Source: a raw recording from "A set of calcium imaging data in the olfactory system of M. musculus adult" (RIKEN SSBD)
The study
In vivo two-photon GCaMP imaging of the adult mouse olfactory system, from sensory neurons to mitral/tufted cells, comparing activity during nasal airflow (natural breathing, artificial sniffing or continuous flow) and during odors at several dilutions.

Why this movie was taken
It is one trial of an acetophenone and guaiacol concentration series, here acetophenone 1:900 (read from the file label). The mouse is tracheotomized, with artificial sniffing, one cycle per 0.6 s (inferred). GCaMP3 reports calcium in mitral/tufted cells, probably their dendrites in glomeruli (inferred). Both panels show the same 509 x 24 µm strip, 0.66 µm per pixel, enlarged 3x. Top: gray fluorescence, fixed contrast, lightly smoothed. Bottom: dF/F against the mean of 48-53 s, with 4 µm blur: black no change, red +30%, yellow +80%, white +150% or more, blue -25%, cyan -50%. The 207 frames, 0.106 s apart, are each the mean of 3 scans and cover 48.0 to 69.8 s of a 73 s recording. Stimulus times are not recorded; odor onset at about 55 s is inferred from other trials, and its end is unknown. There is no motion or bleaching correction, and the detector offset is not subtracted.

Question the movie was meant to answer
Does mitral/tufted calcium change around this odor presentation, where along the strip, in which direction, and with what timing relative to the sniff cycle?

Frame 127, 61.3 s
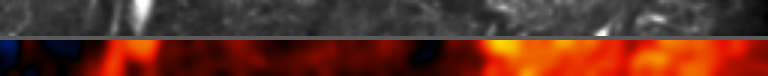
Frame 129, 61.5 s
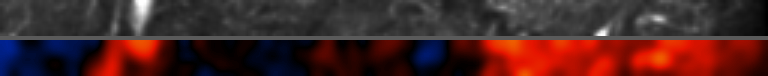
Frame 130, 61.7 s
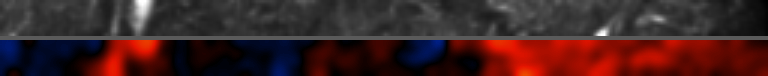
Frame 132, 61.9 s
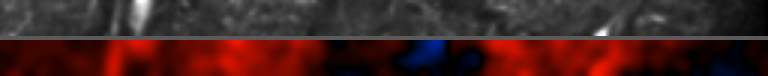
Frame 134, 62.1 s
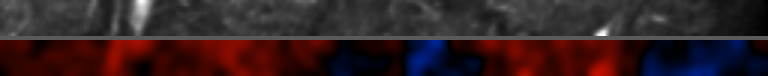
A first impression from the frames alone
After the odor, one roughly 100 µm domain keeps airflow beats about three times higher above baseline for at least 8 s, while the near end only returns to its pre-odor swing. Seen in frames: before the odor, this domain and the near end both beat by about 5-6% around the mean. From 61.9 s the domain peaks at about 17-27% above baseline every 0.6 s and stays about 3-8% up between beats, with no clear decay by 69.8 s. Its border near the middle is sharp and stable. The near end beats in phase but peaks only at about 7-11% and still falls to or below baseline. Inference: a plain increase in airflow should enlarge the beats of both airflow-driven domains, so a gain change confined to some glomeruli is more interesting. It could be a lasting release from inhibition, potentiation of sensory input, or residual odor at low concentration driving a glomerulus that was inhibited at full concentration. The effect outlasts the inferred odor by more than ten sniffs. My notes say it recurs in other trials, including guaiacol, which argues for something shared by the trials.

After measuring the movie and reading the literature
After odor, one glomerular patch beats more strongly
In all five recordings examined from one mouse, after a few seconds of odor a patch about 100 µm wide of smell-processing output cells responds to each puff of air 1.3 to 2 times as strongly as before for at least 7 seconds, on a raised floor, while two nearby patches respond less; the cause is untested.

The cause is untested: these movies have no blank trial, airflow record, sensory-axon signal or drug. What follows is one strip in one mouse, five trials.

Between odors, mitral/tufted dendrites here pulse with every artificial sniff, presumably driven by airflow. After the odor one patch about 100 µm wide pulses harder. In the main movie its half-amplitude grows 1.69-fold, not three-fold, on a mean raised by about 14%. All five trials show it, from 1.31 to 2.05, always more than the near end (1.00-1.31). Middle and far domains pulse less in five of five (0.41-0.50 or 0.07-0.77). A third odor-excited domain does not follow: its tiny beats are larger in four of five. So excitation by odor does not by itself predict a weaker beat.

Averaging three scans and fitting 0.6 s beats treat before and after alike, and the 4 µm blur is small beside the patch. Gray and color panels give the same ratio in the domain. A constant detector offset cannot change it, but dividing by current fluorescence shrinks it to 1.16-1.56. Lateral motion is sub-pixel. Fine structure changes slightly, most in the 1:100 trial, so a small focus change is possible there. The 22 s excerpt hides the end of the effect.

The best guess is release from inhibition. The patch's beats shrink during odor in five of five, and its rise follows the fall of the odor-driven domains by 0.3-1.5 s in five of five. Several results go against it. Its mean is below baseline during odor in only three of five, and less suppression goes with a larger after-effect (rho +0.9, n=5). The near end loses more beat yet ends less raised in five of five. Timing does not co-vary across trials. Residual odor remains a serious rival, although the patch does not rise at odor onset in four of four acetophenone trials.

'Gain' is not shown. Near end and patch lie on one line of beat size against mean shift (r=0.98, n=10). A raised baseline acting through a threshold, or the curved response of GCaMP3, would be enough.

The nearest opened paper, PMC3578271, already reports rebound above the pre-stimulus rate after odor inhibition, in juxtaglomerular neurons. An odor afterimage in the bulb is known by title only (PMC3761593, unavailable), and the likely source, Iwata et al. 2017, could not be read. What remains is a measured seconds-long after-effect on airflow beats in output dendrites, repeatable but unexplained.

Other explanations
1. Residual odor at low concentration driving this domain (about 25%). For: raised mean, slow decay, largest effect in the strongest trial (1:100, 2.05), enlarged tiny beats of the 'odor' domain in 4 of 5 trials. Against: no rise above the pre-odor range at odor onset in 4 of 4 acetophenone trials (the guaiacol trial reaches +0.023 against a pre-odor maximum of +0.021), although concentration also passes through low values then; middle and far end below baseline; 1:8100 trials of both odors show the effect. Dilution and file order are confounded, with one trial each.

2. Changed airflow or valve pressure (about 12%). For: no flow record or blank. Against: middle and far go down while the domain goes up in 5 of 5, which a common input change cannot give without opposite flow curves or inhibition.

3. Sensory-axon potentiation, cortical or modulatory feedback (about 13%). Not testable here.

4. Artefact (about 5%). Lateral motion, saturation and color coding were excluded as main causes. Image structure in the domain changes slightly in 5 of 5 (pre/post correlation 0.93-0.99), lowest in Acp100, the largest effect, so a small focus change is not excluded there. Gua8100 keeps 0.988 and still shows 1.31.

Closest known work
NEAREST OPENED: PMC3578271 (passages): mouse juxtaglomerular neurons; odor-inhibited cells resumed firing at offset and 4 of 7 showed a rebound above the pre-stimulus rate; of responding glomerular regions 11% were INHIBITED and 2% OFF. Same: activity reduced by odor, then above baseline after offset. Differs: cell type, and no sniff-locked airflow response measured after odor. Left as new: the size and at-least-7-s duration of enlarged airflow beats in M/T dendrites, with reduced beats in two other domains.

PMC3761593 (Patterson, Lagier & Carleton 2013; NOT available): title, from reference lists in checks, reports odor representations persisting as an afterimage.

Matsumoto et al. 2009 and Balu & Strowbridge 2007: reference-list titles only: persistent discharge and rebound discharges of mitral cells.

PMC8059884 (passages): some odor-excited glomeruli have glutamate signals onto M/T dendrites that return slowly after offset.

PMC3610170 (passages): apparent offset responses in awake mice come from sniff bursts; here the beat rate is unchanged (1.67 vs 1.675 Hz).

PMC7378796 (passages): sniff-locked GCaMP signals in bulb output neurons.

PMC13116878 (passages): airflow-driven basal glomerular activity; no after-odor change in the passages read.

PMC5719977, PMC3432043, PMC4219419 (searched): nothing matching returned.

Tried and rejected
Three-fold beat gain: rejected; 1.31-2.05 plus a pedestal, and 1.16-1.56 after dividing by current fluorescence in the four trials whose output was printed in full for this measure or remained visible (Acp8100: 1.28).
'Odor-excited domains go down' as a general rule: narrowed; 2 of 3 do, the third does not.
Gain independent of the mean: not supported.
Rebound proportional to suppression: came out against, between domains and across trials.
Trial-by-trial timing link with neighbors' fall: not significant, n=5.
An earlier measure (first time above 1.15x the pre-odor peak) put the domain's rise before the middle's half-fall in 2 of 5 trials; it is a single-beat crossing, so the half-rise of a 0.6 s running mean was used instead. Both are reported.
Sniff-rate change, lateral motion, one bright structure: rejected.
Clean dilution dependence: not established; one trial per dilution, file numbers in dilution order.

